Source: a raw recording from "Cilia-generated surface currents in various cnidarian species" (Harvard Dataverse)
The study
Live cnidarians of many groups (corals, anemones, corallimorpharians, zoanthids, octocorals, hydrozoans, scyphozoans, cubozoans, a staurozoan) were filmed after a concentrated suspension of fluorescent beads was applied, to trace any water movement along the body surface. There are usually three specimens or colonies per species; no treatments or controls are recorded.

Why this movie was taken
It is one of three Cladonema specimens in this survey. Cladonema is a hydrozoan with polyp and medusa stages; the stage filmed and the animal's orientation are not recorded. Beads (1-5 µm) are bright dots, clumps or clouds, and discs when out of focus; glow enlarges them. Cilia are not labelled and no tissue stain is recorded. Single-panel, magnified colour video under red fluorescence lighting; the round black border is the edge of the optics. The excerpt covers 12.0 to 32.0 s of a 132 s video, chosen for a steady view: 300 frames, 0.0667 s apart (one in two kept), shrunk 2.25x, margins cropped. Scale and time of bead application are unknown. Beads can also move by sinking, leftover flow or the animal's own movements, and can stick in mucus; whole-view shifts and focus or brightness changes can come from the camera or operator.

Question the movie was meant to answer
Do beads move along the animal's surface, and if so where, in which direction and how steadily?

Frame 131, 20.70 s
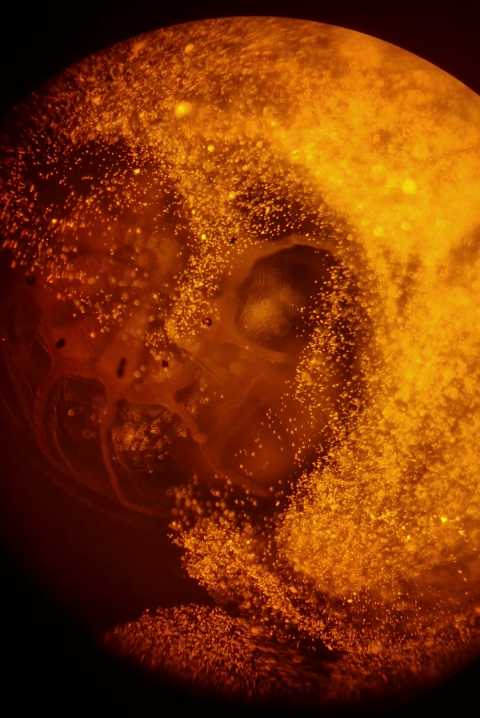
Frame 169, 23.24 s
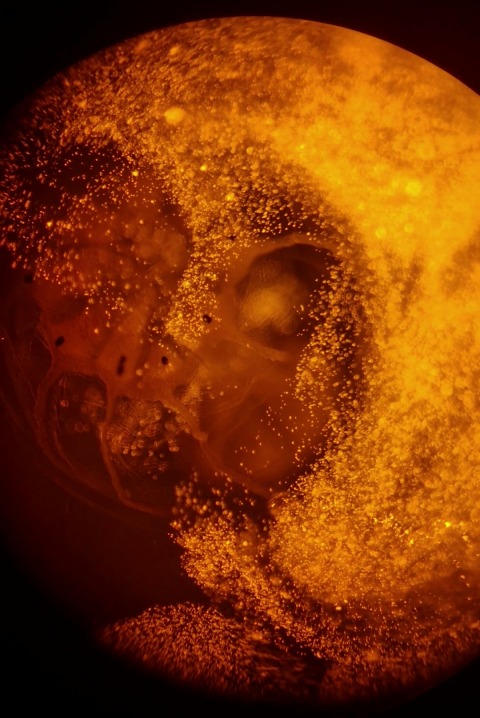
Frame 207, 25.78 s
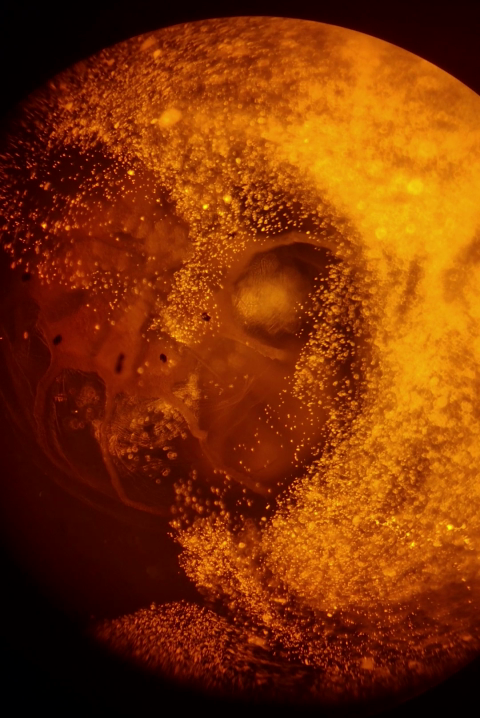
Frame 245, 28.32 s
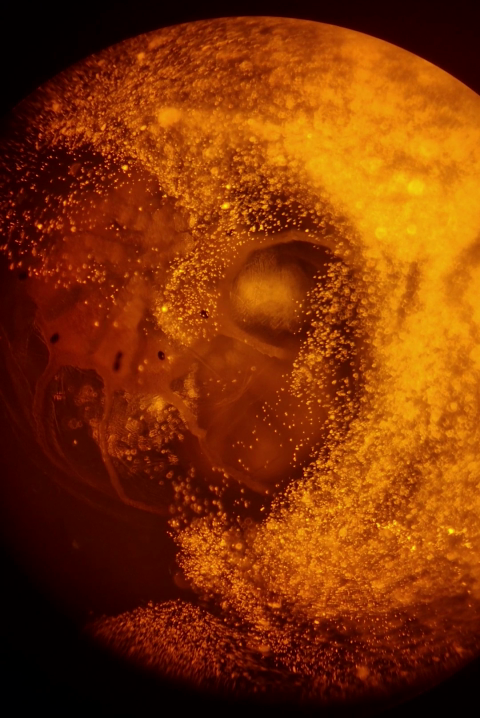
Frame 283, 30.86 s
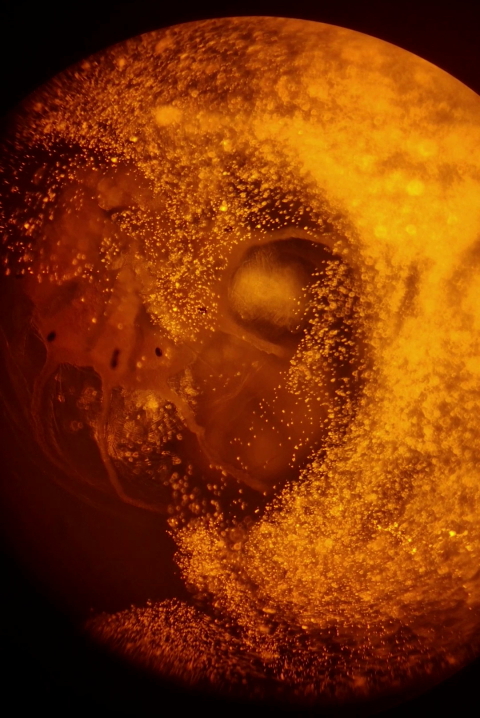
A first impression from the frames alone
Inflow persists at a low plateau without a visible swimming pulse. Seen: after the early peak the stream slows, then continues in one direction for about 7 s while tentacles nearly hold still, ocelli only creep and the hollow keeps about the same width. Inference: a decaying elastic refill should keep fading, so a plateau suggests a second, steadier motor, such as cilia on the margin or bell lining, or slow tonic deformation. Cilia are not visible and the motor is unresolved.

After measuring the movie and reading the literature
Jellyfish keeps drawing in water between beats
In one small jellyfish, water kept flowing into the bell at a nearly even speed for about seven seconds without a visible swimming beat, while parts of its body were still slowly spreading; slow re-opening of the bell is the likeliest cause, but neither it nor beating cilia was tested directly.

The tests that would settle the cause could not be run: bell volume in three dimensions, flow with muscle relaxed, and imaging of cilia. The proxy available, whether inflow follows the spreading of body landmarks, came out mixed. What follows is therefore a confirmed flow with a probable, untested cause.

The animal looks like a medusa seen through its bell (stage inferred). Beads first move outward, then a jet enters past the margin. In specimen 1, one of three animals, median neck speed falls from about 4.25 px/frame and stays at 1.67-2.13 from frame 153 to 264, with no significant slope; a floor fits much better than decay to zero. Tissue and free cloud move far more slowly, and frame-difference spikes lie outside the window.

The plateau is local. The tip slows, the upper neck speeds up, and a fold beside the jet creeps, then snaps aside at frames 266-272. Nor is the body still: two of three landmark hulls expand at a rising rate, while one is nearly flat. Fading refill, continued opening and changing aperture together could make a flat speed.

Several measurements oppose a simple mechanical account. At frames 100-125 all three hulls shrink while inflow is strong. After frame 276 two expand faster while neck speed drops, although the stream is wider.

Specimen 2 draws in a plume, expels it, pauses and refills. One landmark pair of five follows the flow through outflow, onset and fading; a second agrees in part; three involving the poorly tracked corner do not. The best pair still lengthens during the pause. Inflow is about zero in that single pause, which argues against a constantly effective pump unless the mouth was closed. Refill slows afterwards, but the last two seconds are flat and a small floor is not excluded. Specimen 3 has no clear stream.

Two-dimensional projection could hide volume change or create apparent strain. Fixed-point sampling and medians can make a shifting jet look steady: the 90th percentile rises. The 20 s excerpt ends soon after the plateau, so its recurrence is unknown. Drift in a similar direction exists at about a fifth of stream speed.

The source paper reports no hydrozoan surface currents; the passages read do not discuss bell refilling. The nearest opened result is Eutonina, where relaxation draws fluid into the bell and motion outlasts refilling. What remains is one prolonged Cladonema case. Slow deformation is seen but not shown to drive the flow; cilia are neither seen nor excluded.

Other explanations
Steady ciliary motor on margin or subumbrella: about 10%. For: fitted floor in specimen 1; flow does not track strain throughout; specimen 2 speed is about flat in its last 2 s (median 0.53-0.60, p90 1.21-1.34 px/frame). Against: one pause in specimen 2 (frames 93-118) has median speed -0.09 to +0.09 px/frame with beads at the mouth, though the mouth may have been closed; the source paper reports no surface currents in hydrozoans. The floor in specimen 2 is poorly constrained (p90 0.37 +/- 0.80 px/frame; median fit degenerate), so a small one is not excluded.
Aperture change alone keeping fixed-point speed up while flux falls: about 20% as main cause, likely as contributor. For: upper neck speeds up, tip slows, fold moves. Flux at crop y=120 is flat to falling (about 40-70 px2/frame, one -9 outlier), but contaminated by the fold.
Ambient drift, sinking or density current: about 10%. For: cloud drifts steadily in a similar direction. Against: 5-6 times slower than the stream; the stream reverses.
Other or unresolved, including internal recirculation: about 5%. Camera artefact: below 2%.

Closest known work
PMC6784291 (opened in passages), Eutonina indicans hydromedusa: nearest result. Fluid enters the subumbrellar cavity during bell relaxation and often keeps rotating after the bell is refilled. Same: relaxation inflow in a hydromedusa, seen through the bell, with motion outlasting refilling. Differs, and left as new: one Cladonema specimen with a roughly 7 s nearly constant mid-neck inflow; no such plateau in the passages read.
PMC13111671 (opened in passages), source paper: same dataset; reports no hydrozoan surface currents, does not treat bell inflow.
PMC3492145 and PMC8180259 (not opened; hits): medusa bell kinematics, not tested as matches.

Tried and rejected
Affine strain from 12 landmarks: residuals 1.3-3.6 px before frame 200, guide only. Column flux: contaminated by fold motion and correlation outliers. Apparent counterflow left of the jet: a moving tissue fold, not a bead stream. Plume brightness as integrated inflow: rises then flattens, confounded by focus, saturation and recirculation. Early landmark tracks before about frame 80 jumped. Specimen 2 corner and wall tracks unreliable around frames 75-105, so their disagreement is weak evidence but is reported. Specimen 3 flow maps: no coherent stream. Searches on medusa cilia, interpulse flow and mesogleal creep: no match for a pulse-free plateau. Dropped from my first draft: that specimen 2 inflow simply follows expansion and that no separate pump is needed.

